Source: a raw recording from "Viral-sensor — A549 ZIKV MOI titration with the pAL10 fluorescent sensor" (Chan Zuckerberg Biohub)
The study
Live A549 human lung adenocarcinoma cells carrying the pAL10 fluorescent Zika-virus sensor were filmed in an uninfected control well and in wells given Zika virus at MOI 0.2, 1 or 5, with 16 fields per condition. The collection is part of a viral-sensor timelapse effort pairing label-free phase with the sensor readout.

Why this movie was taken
It is one field of the MOI 0.2 well (06), the lowest dose; it was not chosen for what it shows. Left: confocal fluorescence, white = pAL10, archive projection that may not span the cells' whole depth, gamma 0.7, fixed contrast, brightest parts may saturate. Right: label-free phase, same field, one plane. From general knowledge, not the record, such sensors are anchored in the endoplasmic reticulum and move into the nucleus once cut by the viral protease. 100 frames, 30 min apart, 0 to 49.5 h after the first frame; time since infection is not recorded. 0.412 µm per pixel. No correction for bleaching, drift or focus. Fields of one well may overlap, so they are not independent replicates.

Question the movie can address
Where is the sensor signal in each cell over time, does it change, and how do the cells look and behave in phase?

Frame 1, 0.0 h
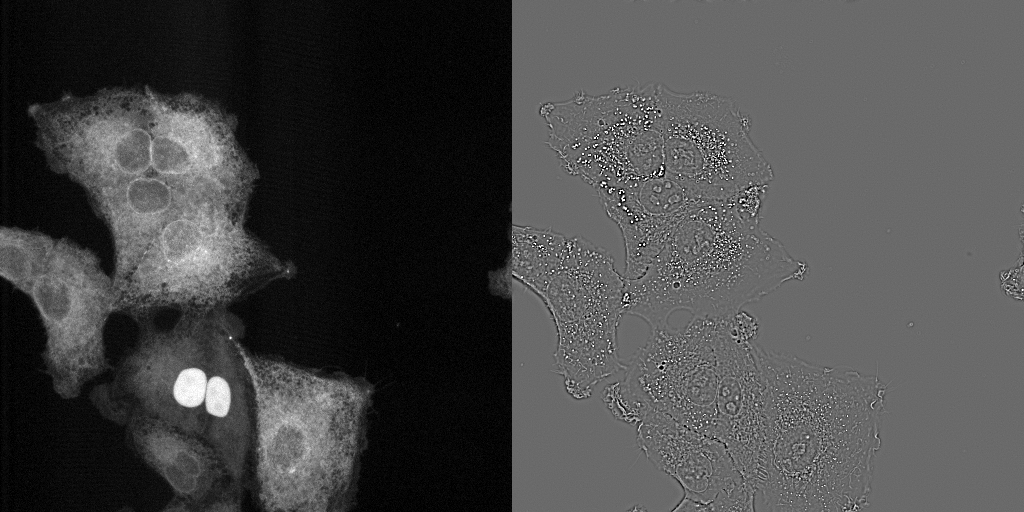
These A549 lung epithelial cells carry pAL10, a reporter for the Zika protease. Sensors of this type are generally tethered to the endoplasmic reticulum (ER), where flaviviruses make and process their polyprotein. When NS2B-NS3 cuts the tether, the fluorescent part is freed and imported into the nucleus. The experiment asks which cells make that switch, when, and what becomes of them. At MOI 0.2 most cells should escape the first round of infection, so later switching could reveal spread.

Most cells here still hold the sensor uncut: it fills a lacy cytoplasmic network, thinning toward the cell edges, and outlines the nuclear envelope, which is continuous with the ER, around darker nuclei. One territory in the lower cluster has already switched. Its two adjacent nuclei are intensely bright, while its cytoplasm is dim, as expected if the pool has moved from ER to nucleus. The pair probably belongs to one binucleate cell or to recent daughters. Infection is the obvious candidate cause but is doubtful this early: a field from the MOI 5 well shows no filled nucleus at this time, so virus-independent release of the sensor is at least as likely. Two uninfected fields show none either, so such release would have to be rare.

In phase, the switched cell is still spread and attached, with visible nucleoli, much like its neighbours. Protease activity, if that is the cause, has therefore not yet brought obvious cell damage. Refractile granules, probably lipid droplets or vesicles, crowd around several nuclei in unswitched cells too.

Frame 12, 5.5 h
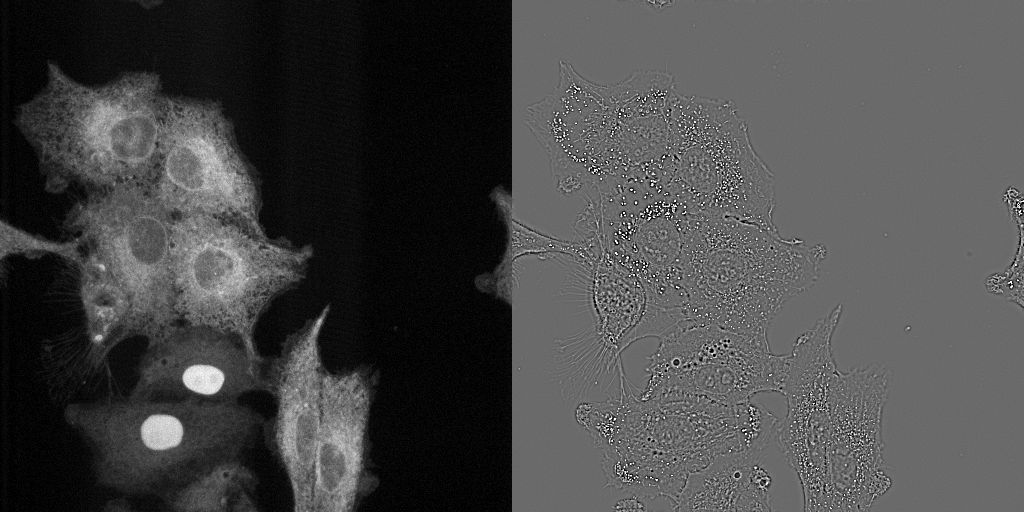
No further cell has switched: sensor in the fully visible unswitched cells remains in the ER and around dark nuclei, so filled nuclei are still confined to the original pair. That pair is two cells rather than one binucleate cell. Their nuclei drift apart and a gap and then a clear border appear between their cytoplasms, so they may be sisters that inherited one pool of freed sensor, or two neighbours that switched separately. Both crawl and remain spread. Larger vesicles line the upper one, but an unswitched cell below has some too, so they are not clearly viral.

The unswitched neighbour beside them divides: between 1 and 2 h it gives way to two small, rounded daughters on retraction fibres, which respread by 3 h with dark nuclei. Mitosis therefore did not by itself leave the sensor nuclear, making division a less likely cause of switching.

By 5.5 h another unswitched cell, on the left, has abruptly contracted onto retraction fibres, with bright clumps inside. It may be entering mitosis or becoming stressed.

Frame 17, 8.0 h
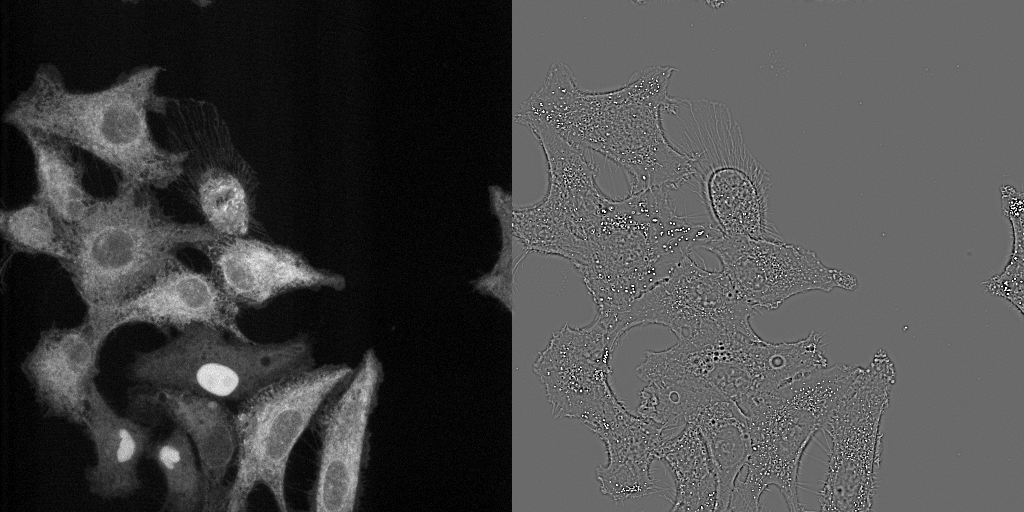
The lower switched cell divides, showing that its sensor is now a freely diffusing nuclear protein. At 7.0 h the cell has contracted and the signal floods evenly through it, as expected when the nuclear envelope breaks down. Two rounded daughters appear at 7.5 h, and by 8.0 h each has a compact, bright, irregular nucleus, so the freed sensor is probably re-imported as envelopes reform. Switching, whatever its cause, has thus not blocked division. The count of switched cells rises to three by inheritance, with no new switch visible.

Unswitched cells behave differently. The cell below the upper pair contracts at 6.5 h with sensor held in clumps around a dark centre, consistent with ER excluded from chromosomes, and splits by 7.0 h into daughters with dark nuclei. The contracted left cell was probably also mitotic rather than stressed: it gives way to smaller, respreading cells. Another cell, at upper right, has now contracted onto retraction fibres, probably entering mitosis.

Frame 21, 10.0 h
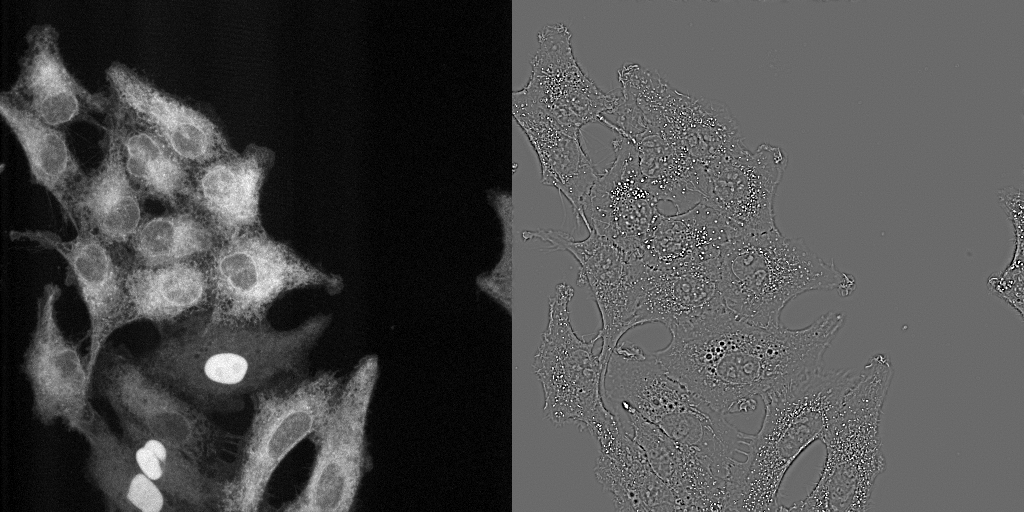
The unswitched cells are proliferating, and three more divide while keeping the sensor on their ER. The contracted upper-right cell is two daughters by 8.5 h. The large top cell rounds at 8.5 h and splits by 9.0 h, and the central cell follows half an hour later. Each rounded cell holds the sensor in bright clumps around a dark centre, probably ER pushed aside by the spindle and chromosomes. The daughters are compact with indistinct nuclei at first. By 10.0 h all six are respreading, with sensor-rimmed nuclei and no switch, which strengthens the case that envelope breakdown does not release the tethered reporter.

The three switched cells remain the only ones. The two daughter nuclei have enlarged and lie close together, one of them lobed, probably still reshaping after mitosis. Large vesicles crowd the upper switched cell's nucleus, but the dim, dark-nucleated cell below has them too. Division is thus enlarging the unswitched pool, with no spread detectable.

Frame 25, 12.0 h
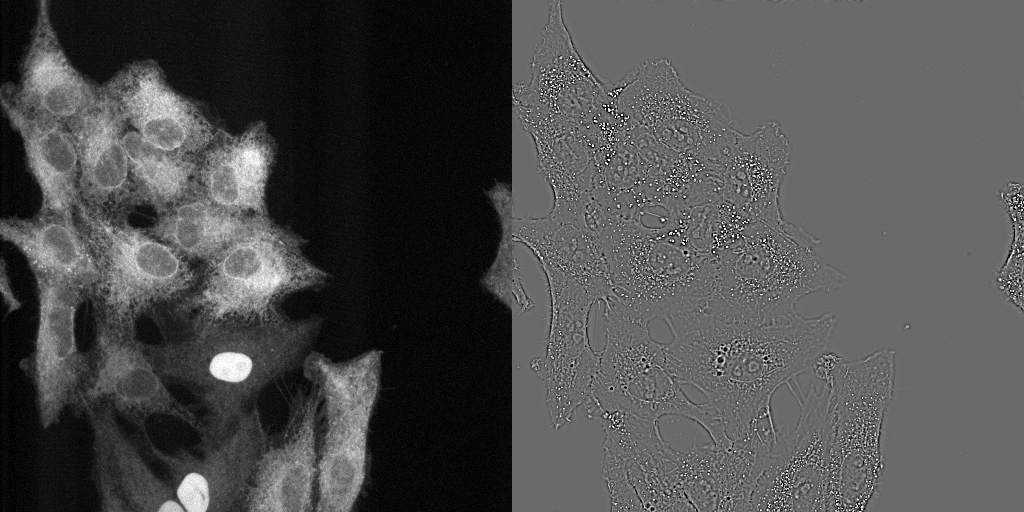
The system is in a lull between divisions: no cell rounds up, and no further nucleus fills with sensor. The recent unswitched daughters spread instead, and by 12.0 h those in the middle of the cluster have a wider, lacy ER around large, sharply rimmed nuclei. That pattern about three hours after mitosis fits completed envelope rebuilding with the tether still intact, so any protease activity in them remains below what this reporter shows.

The upper switched cell keeps its bright nucleus and dim cytoplasm, so the freed sensor stays nuclear. Darker patches inside that nucleus are probably nucleoli that exclude it. The cell remains flat and attached, with its large vesicles still clustered beside the nucleus. The two switched daughters shift together toward the field edge, and the lobed nucleus becomes more oval, supporting postmitotic reshaping over fragmentation.

Gaps bridged by thin fibres open between the lower cells, switched and unswitched alike, so they probably reflect crawling rather than viral damage. The dim unswitched cell still has a dark nucleus despite bordering switched cells.

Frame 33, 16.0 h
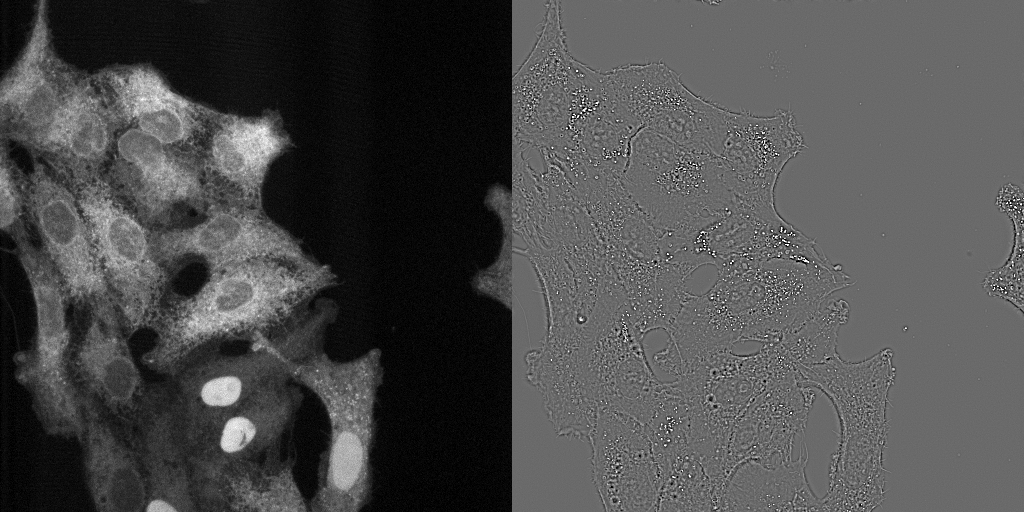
A new cell switches, the first conversion caught in progress here. The elongated cell at the lower-right margin still has a rimmed, dark nucleus at 12.0 h. Its nucleus nearly matches the cytoplasm by 13.5-14.0 h, is clearly brighter by 14.5 h, and stands out strongly by 15.5-16.0 h as the cytoplasm dims and becomes speckled. This gradual rise over about two hours, without rounding, fits viral protease cutting tethered sensor faster than the ER pool is replaced, with the freed part imported through an intact envelope. Mitosis is therefore not needed.

From 12.5 h this cell reaches a thin process along the upper switched cell, but flavivirus infection generally takes many hours to build up protease, so that contact is unlikely to be the cause. Earlier spread and slow first-round infection both remain possible.

One switched daughter has crawled away from its sister, up beside the upper switched cell, so its motility persists. The other fully visible cells keep sensor on the ER, including the dim neighbour, so bordering switched cells has not been sufficient so far.

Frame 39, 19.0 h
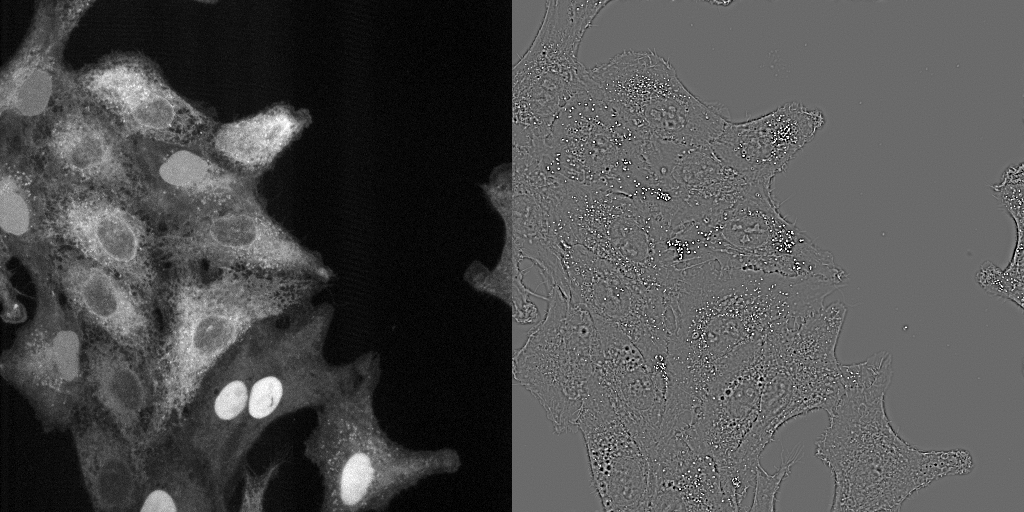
Sensor cleavage now becomes widespread: four more cells switch within about three hours, none rounding first. The nuclei of the left-edge and lower-left cells draw level with their cytoplasm around 16.5 h and stand out by 17.0-18.0 h. The upper-middle cell goes from rimmed nucleus to level at 17.0 h and clearly filled by 18.0 h, and the upper-left cell follows by 19.0 h. In each, the rim disappears into an even nuclear fill while the lacy ER signal dims, leaving puncta in some. These may be leftover sensor on clumped or remodelled ER, but that is a guess.

The near-synchrony suggests these cells were infected at similar times. In a field infected at MOI 5 nuclei begin filling over much the same hours, 11.5 to 16.5 h, so a shared first round of infection is more likely here than spread from neighbours. Nor do the cells form an expanding ring: the dim cell between the lower-left switcher and the original switched cells keeps a dark nucleus.

The lower-right cell's nucleus brightens further, so cleavage and import continue, yet it spreads and extends a broad process. Protease activity still precedes visible damage.

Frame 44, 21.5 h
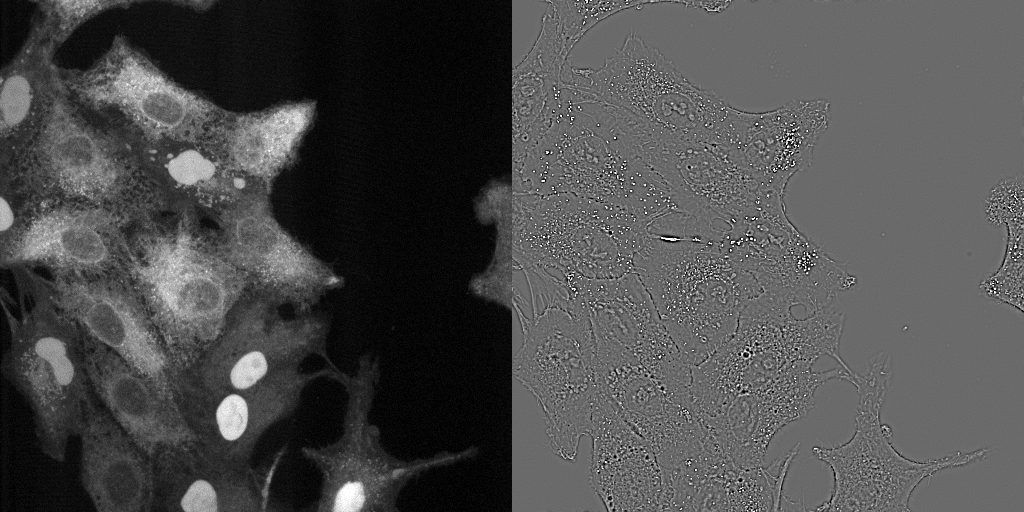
Cleavage continues in cells already switched, and some of them now change shape. The upper-left cell's nucleus sharpens into a bright oval as its cytoplasm dims, while no new cell clearly fills its nucleus. The middle-right cell's nucleus is now close to its cytoplasm in brightness, but its rim persists, so its sensor remains largely uncut.

Two recent switchers deform their nuclei: the lower-left one becomes bilobed, and the upper-middle one turns knobbly from 20.0 h, with bright bodies beside it. Zika is known from other work to remodel ER and cytoskeleton around the nucleus and indent it, which could be happening here. The bodies may be nuclear fragments or sensor aggregates. Both cells stay spread, so this is not clear evidence of death.

The lower-right switched cell withdraws its broad flanks into thin processes between 19.5 and 20.5 h, leaving a fine bridge to its switched neighbour. This may be early loss of adhesion or ordinary crawling; the long-switched pair stays flat with smooth nuclei.

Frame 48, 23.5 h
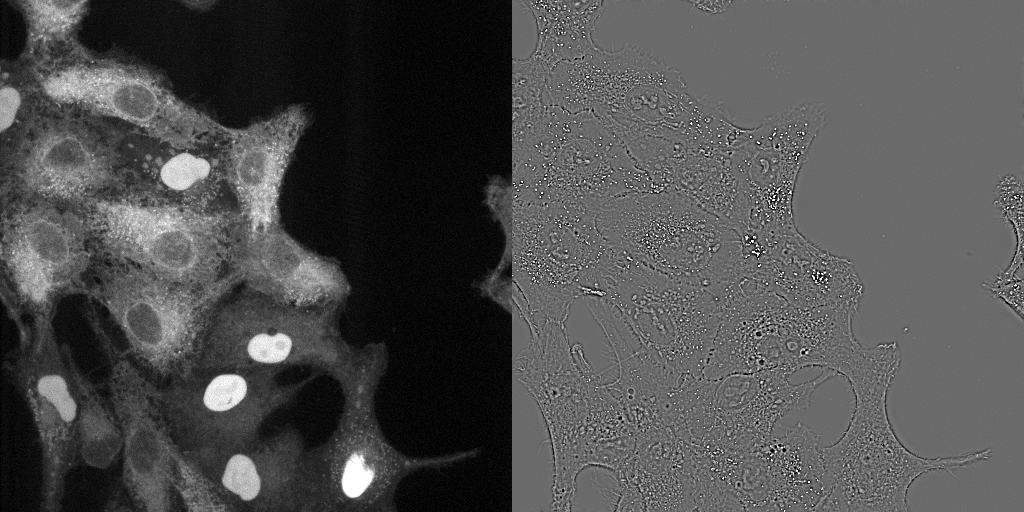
Sensor cleavage pauses in the cells we can score, while recent switchers keep deformed nuclei. The upper-middle nucleus goes from knobbly to an oval that still carries a rounded lobe at 23.5 h, and the bodies around it persist, although the largest has dimmed. Its nuclear sensor rises by about a fifth over these two hours, so it still retains what it imports, which argues against nuclear breakup and favours mechanical deformation. The lower-left nucleus stays elongated and notched, and the lower-right switched nucleus gains an irregular cleft on one side while its cell stays spread. In the long-switched upper cell, a dark, sensor-free vesicle moves up to the nucleus and by 23.5 h sits in a round notch, so it is probably denting the envelope.

The lower-right switched cell broadens its bridge to the upper switched cell and stays anchored. Its earlier withdrawal now looks more like crawling than failing adhesion.

A dim unswitched cell near the bottom divides with its sensor still tethered. At 22.0 h a sensor-free band, probably aligned chromosomes, crosses it; by 22.5 h two compact bodies have replaced it, and by 23.5 h the upper daughter has a rimmed nucleus darker than its cytoplasm. Other unswitched cells keep sharp nuclear rims and lacy ER while gaps open between the left-hand cells.

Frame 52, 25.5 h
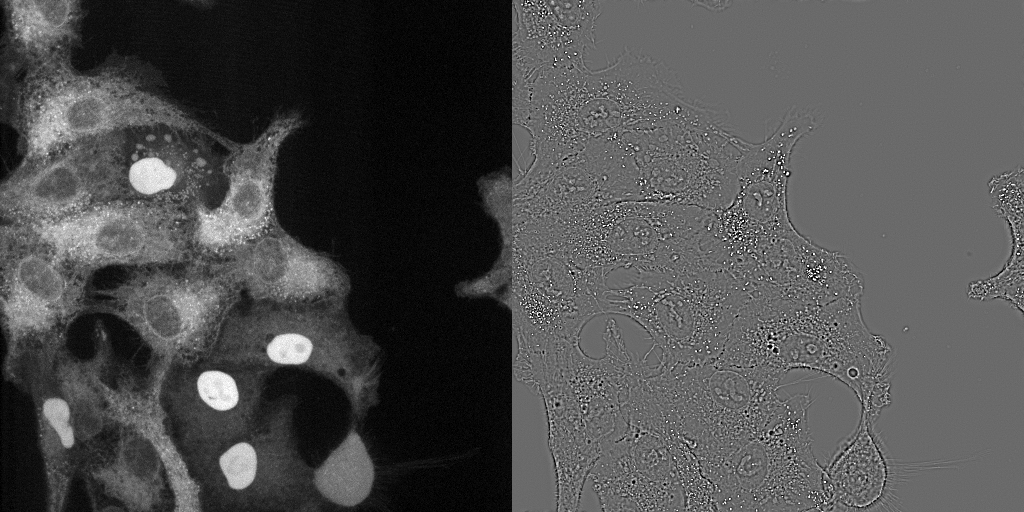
The lower-right switched cell rounds up and loses the barrier between nucleus and cytoplasm. Its nucleus, already notched at 23.5 h, becomes more deeply indented and ragged by 24.5-25.0 h while the cell stays spread. Within the next half hour the cell pulls into a teardrop on retraction fibres, and freed sensor floods it evenly, with no nucleus distinguishable. This matches the earlier switched cell just before division, so mitotic envelope breakdown is likely. The retained signal argues against gross plasma-membrane rupture, but the preceding nuclear distortion leaves early death with a leaky envelope possible. Two daughters with refilled nuclei would decide it.

The other switched nuclei become rounder: the upper-middle one still has its lobe at 24.0 h but has nearly lost it by 25.5 h, and the upper cell's vesicle notch disappears, so both deformations were reversible. Bodies around the upper-middle nucleus persist, so they are not simply transient by-products of the folding.

No new switch is clear. The middle-right cell's nuclear rim persists, and unswitched cells continue to retract from neighbours.

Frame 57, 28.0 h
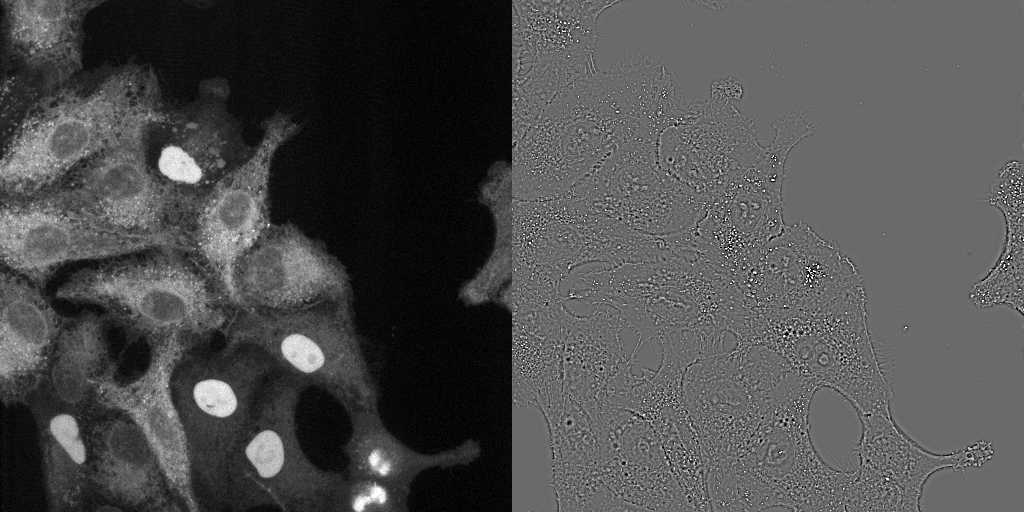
The lower-right switched cell completes mitosis, which settles the earlier doubt about early death. It is fully rounded at 26.0-26.5 h, with freed sensor spread evenly through it, and splits into two small daughters by 27.0 h. Half an hour later sensor is concentrated in compact, lobed nuclei as the daughters flatten, consistent with envelopes reforming and import resuming. By 28.0 h one sends out a broad process ending in a ruffled tip. Protease activity, if it drove the switch, has therefore again not blocked division. The segmented nuclei could reflect normal reassembly or missegregated chromosomes; the earlier pair also began irregular.

The upper-middle switched nucleus, nearly round at 25.5 h, pinches into two lobes by 27.0 h and partly smooths by 28.0 h, while the cell pushes a ruffled protrusion into open space. This supports recurring mechanical deformation during movement over fragmentation, although a viral contribution remains possible.

No new switch is clear: unswitched cells keep rimmed nuclei and lacy ER while crawling, and the middle-right nucleus remains close to its cytoplasm in brightness.

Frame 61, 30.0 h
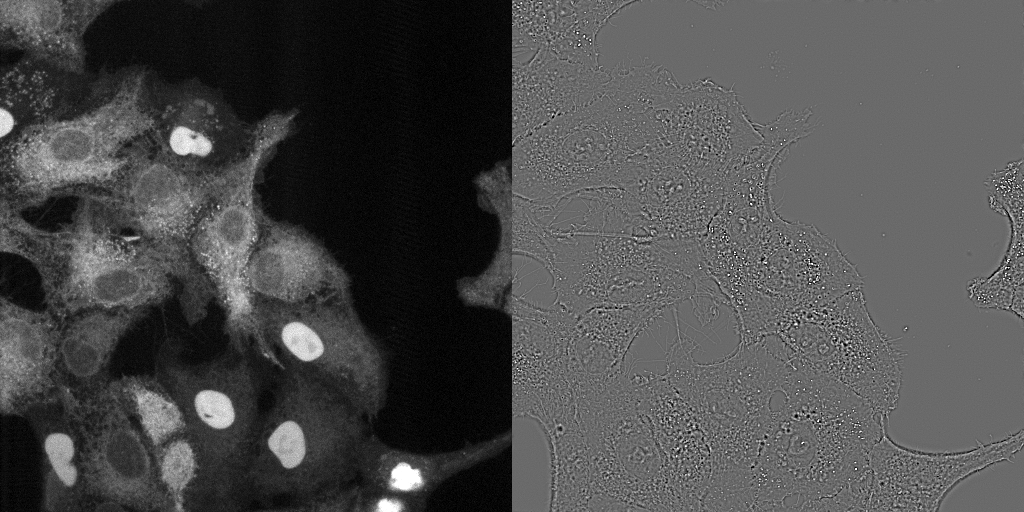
An unswitched cell beside the original switched group divides with its sensor still mostly outside the nucleus. Its arms withdraw by 28.5 h, leaving fine retraction fibres, and two rounded daughters are present by 29.0 h. They are respreading by 30.0 h with granular cytoplasmic sensor and no bright nucleus. The lower-right switched daughters had refilled theirs within about half an hour of splitting, so most sensor here is probably still tethered, although indistinct nuclei leave slight cleavage possible.

Those switched daughters keep intense nuclei that consolidate from separate lobes into compact masses, favouring postmitotic reassembly over fragmentation, and one extends its process to the field edge. The upper-middle switched nucleus folds around a deep notch again while its cell stays spread.

A bright nucleus enters at the upper-left edge within dim, punctate cytoplasm, probably the earlier upper-left switcher crawling back rather than a new conversion. Unswitched cells retract long tails, widening gaps; the middle-right nucleus remains rimmed.

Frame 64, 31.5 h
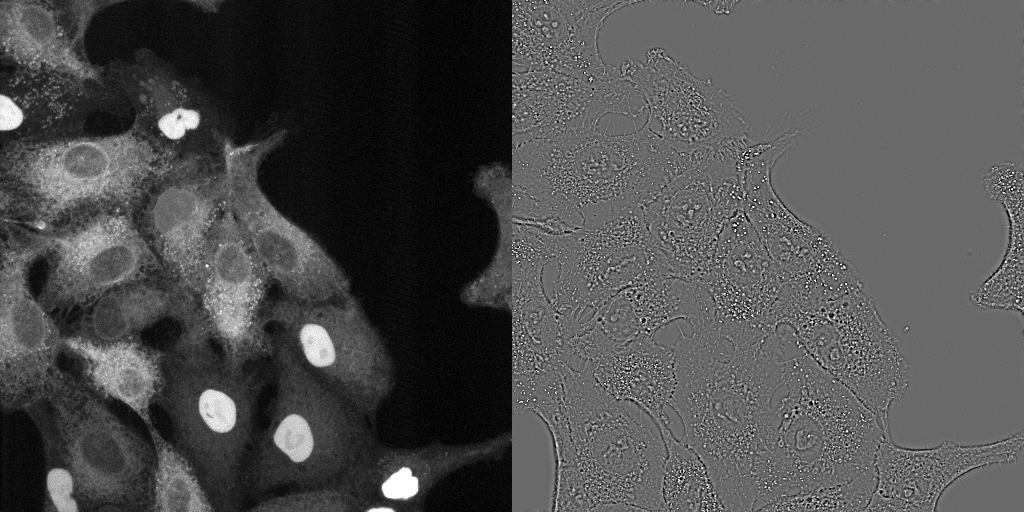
The newly divided unswitched cell settles the question left at 30.0 h: its sensor is still largely tethered. Both daughters spread and extend processes, and by 31.5 h each has a distinguishable nucleus no brighter than its granular cytoplasm, unlike the switched daughters, whose nuclei stay intense.

One central unswitched cell may be starting to cleave sensor. Its nucleus becomes smoother and more evenly filled by 31.0-31.5 h, level with or slightly above much of its cytoplasm, while neighbouring nuclei stay darker. Earlier switchers passed through this state, but its granular cytoplasmic pool persists, so it is only a candidate. The middle-right nucleus is now clearly darker than its cytoplasm, which argues against slow conversion there.

The elongated cell pulls its body back from the free edge, apparently leaving the middle-right cell along that border, while advancing cell margins narrow the gap below. The upper-middle switched nucleus remains deeply notched around a dark, vesicle-like spot, probably local indentation, and its cell stays spread.

